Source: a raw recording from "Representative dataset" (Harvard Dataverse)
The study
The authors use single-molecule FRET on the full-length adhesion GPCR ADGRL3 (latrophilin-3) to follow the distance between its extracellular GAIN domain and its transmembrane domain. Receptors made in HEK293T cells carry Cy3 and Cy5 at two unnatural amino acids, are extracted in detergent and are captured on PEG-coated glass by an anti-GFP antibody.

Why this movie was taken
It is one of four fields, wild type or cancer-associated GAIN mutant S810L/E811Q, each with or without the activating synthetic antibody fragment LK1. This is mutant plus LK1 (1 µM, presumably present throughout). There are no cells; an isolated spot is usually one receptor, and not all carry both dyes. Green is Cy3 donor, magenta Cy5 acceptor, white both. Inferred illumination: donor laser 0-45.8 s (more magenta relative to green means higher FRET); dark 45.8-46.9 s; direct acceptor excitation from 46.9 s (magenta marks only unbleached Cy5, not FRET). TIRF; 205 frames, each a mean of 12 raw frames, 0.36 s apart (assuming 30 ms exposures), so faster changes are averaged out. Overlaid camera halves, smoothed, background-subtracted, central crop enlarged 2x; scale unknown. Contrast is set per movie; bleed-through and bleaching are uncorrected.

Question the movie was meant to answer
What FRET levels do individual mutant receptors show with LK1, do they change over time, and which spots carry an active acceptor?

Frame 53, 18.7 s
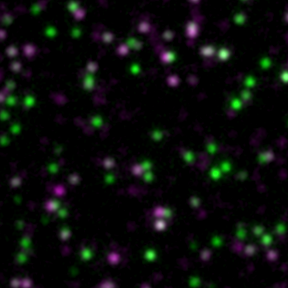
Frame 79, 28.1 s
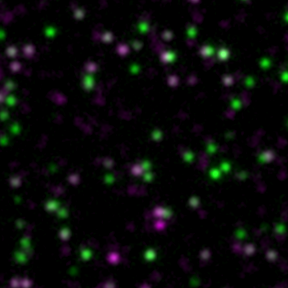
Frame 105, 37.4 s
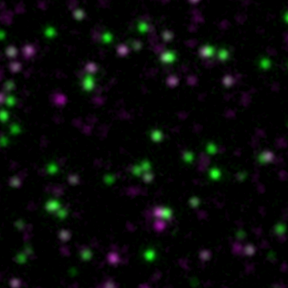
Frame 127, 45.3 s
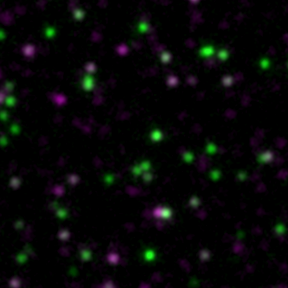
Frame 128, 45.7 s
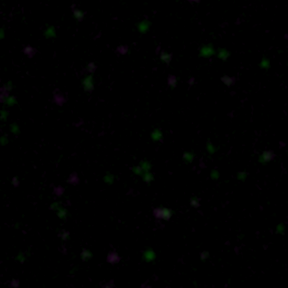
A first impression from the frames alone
One spot passes through five emission states, and its later Cy5-rich loss cannot be permanent Cy5 bleaching. Earlier notes describe pieces of this history separately; together they seem to be one spot. It is dim and shared at the start and Cy3-dominant by 14.4 s. It is much brighter in both dyes at 16.6-18.7 s, strongly Cy5-dominant at 20.9-37.4 s, and a faint residue sharing both dyes from 39.6 s. Direct excitation then shows a bright Cy5 at the same place up to 73.4 s, so the Cy5 emission lost near 39 s was not permanent bleaching of every Cy5 there. The residue resembles the dim level before 14 s. A simple inference is a persistent dim shared receptor plus a second one whose Cy3 woke near 15 s and failed near 39 s. The step to Cy5-dominant near 20.5 s then needs either loss of a Cy3-only component or closure of the GAIN domain. If one receptor made all the steps, it would be a rare staircase from far to close and back.

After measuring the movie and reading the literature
Stepping spot is several dyes, not one receptor
One glowing spot changes colour and brightness in clean steps, but its main steps do not trade green light for red as a single moving receptor would, so it most likely holds at least three dyes, and so more than one receptor, switching on and off independently.

Not tested: unaveraged step counting, a no-receptor control and longer direct excitation. The receptor number and the cause of each dye's switching are therefore inferred, for one spot.

The experiment reads the distance between the GAIN and membrane domains of one receptor from the balance of Cy3 and Cy5 light. A spot must then hold one dye of each colour, and movement must trade one colour for the other. This spot changes colour strikingly but breaks that rule at its main steps.

The history is real. After correction the spot starts dim and shared, becomes Cy3-dominant, gains Cy3 near 13.4 s and a large Cy5 signal near 16 s, then loses its Cy3 at 20.5 s, leaving almost pure Cy5 emission. That ends at 39 s, and a faint residue goes near 44 s. Direct excitation then shows strong, steady Cy5.

The decisive step is at 20.5 s. GAIN closure should turn lost Cy3 light into Cy5 light nearly one for one. Cy3 falls from 0.66 to 0.02, yet Cy5 does not rise. A mainly Cy3 emitter was lost, exposing an independent high-FRET pair that had switched on at 16 s. This needs three dyes; the receptor has two labelling sites. A second receptor is likeliest, a stuck dye possible.

Such steps are not special to this spot: Cy3-only loss with FRET-Cy5 kept occurs in 10 of 175 isolated spots here and in 6 of 134, 8 of 179 and 10 of 150 in the other movies.

The first reader was right that not every Cy5 bleached at 39 s. The spot probably has about four, though that unit is weak, so one could have bleached unnoticed. Cy3 rises by a third of what acceptor loss predicts; only 3 of 60 comparable events are so lopsided. Donor failure is the simpler account, inferred.

The reader's model fails in one respect: Cy3 is essentially zero from 21 to 39 s, so no dim shared receptor persists, and the late residue is under half the early level.

Position does not separate dimer, aggregate and chance overlap: a 0.3-pixel shift is matched by 6 of 16 controls.

One small step at 17.6 s trades Cy3 for Cy5 at constant total. It rests on four frames chosen after looking and a subtraction, in a spot with several acceptors, so it is a lead only.

The nearest opened paper already excludes multi-donor receptor spots (PMC10514447). The source paper could not be opened, so its selection rules remain unchecked.

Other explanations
1. One receptor closing and reopening through all steps: about 3%. Three of its main steps (f38, f45-46, f58) do not conserve emission.

2. One doubly labelled receptor plus a free or nonspecifically stuck dye: about 10%. It supplies three dyes without a second receptor; about four Cy5 speaks against it, but no control was available.

3. The reader's persistent dim shared receptor plus a second one: about 2%. Cy3 is 0.02 throughout f59-108 and the two dim levels differ. Its alternative, loss of a Cy3-only component at 20.5 s, is right in essence.

4. For f109 only, a reversible Cy5 dark state with simultaneous Cy3 dimming: about 15-20%. Cy3 starts rising at f109, one averaged frame before Cy5 falls; this is too little to order the events.

5. Chance overlap rather than one complex: undecided. Low-FRET and Cy5-dominant centroids differ by 0.3 display px, but 6 of 16 control spots shift that much or more between the same windows, so the shift means nothing. A simulation with ideal noise recovers 0.5-2 px shifts; real neighbours and drift make the limit worse.

6. Drift, crosstalk or illumination for the large steps: under 3%.

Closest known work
Nearest: PMC10514447 (opened, passages). Glucagon receptor smFRET; 13% of molecules carried two donors, and only traces with one donor and one acceptor bleaching step, stable total and no blinking were kept. Same: multi-donor receptor spots are known and excluded. Differs: receptor, labelling; no such history in the passages read. What is left as new is only this one spot's particular sequence.

PMC6588349 (opened, passages): mGluR2 pulldown; about 5% of spots show more than three bleaching steps. Differs: obligate dimer, one dye.

PMC9957830 (opened, passages): Cy3.5/Cy5.5 FRET; about 4-10% of traces blink, mostly 1-2 frames. Differs: DNA, other dyes.

PMC12488864 (opened, passages): cites the source's three slow states; no traces.

PMC4027219, PMC11239528: not opened, search results only.

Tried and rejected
Early and late dim levels do not match. Centroid separation is uninformative: 6 of 16 controls shift as much. Donor counting from final Cy3 losses failed: too broad, 0.19-0.90. Slow Cy5 dips in the Cy5-dominant state are not anticorrelated with Cy3 (r = -0.07), though Cy3 there is near zero, so the test is weak.

Across four movies 43 of 56 FRET losses without donor gain leave a live Cy5 and 13 do not; most spots have Cy5 anyway, so this is not an enrichment.

Processing: each frame averages 12 raw frames, which hides fast exchange and event order. Smoothing, half-camera overlay, background subtraction, 8-bit gamma and the central crop could merge emitters and distort absolute levels. Averaging could not make total emission double or halve over tens of frames while neighbours stay put. The clip limits the Cy5 count from above only under direct excitation; donor-phase peaks stay below it.

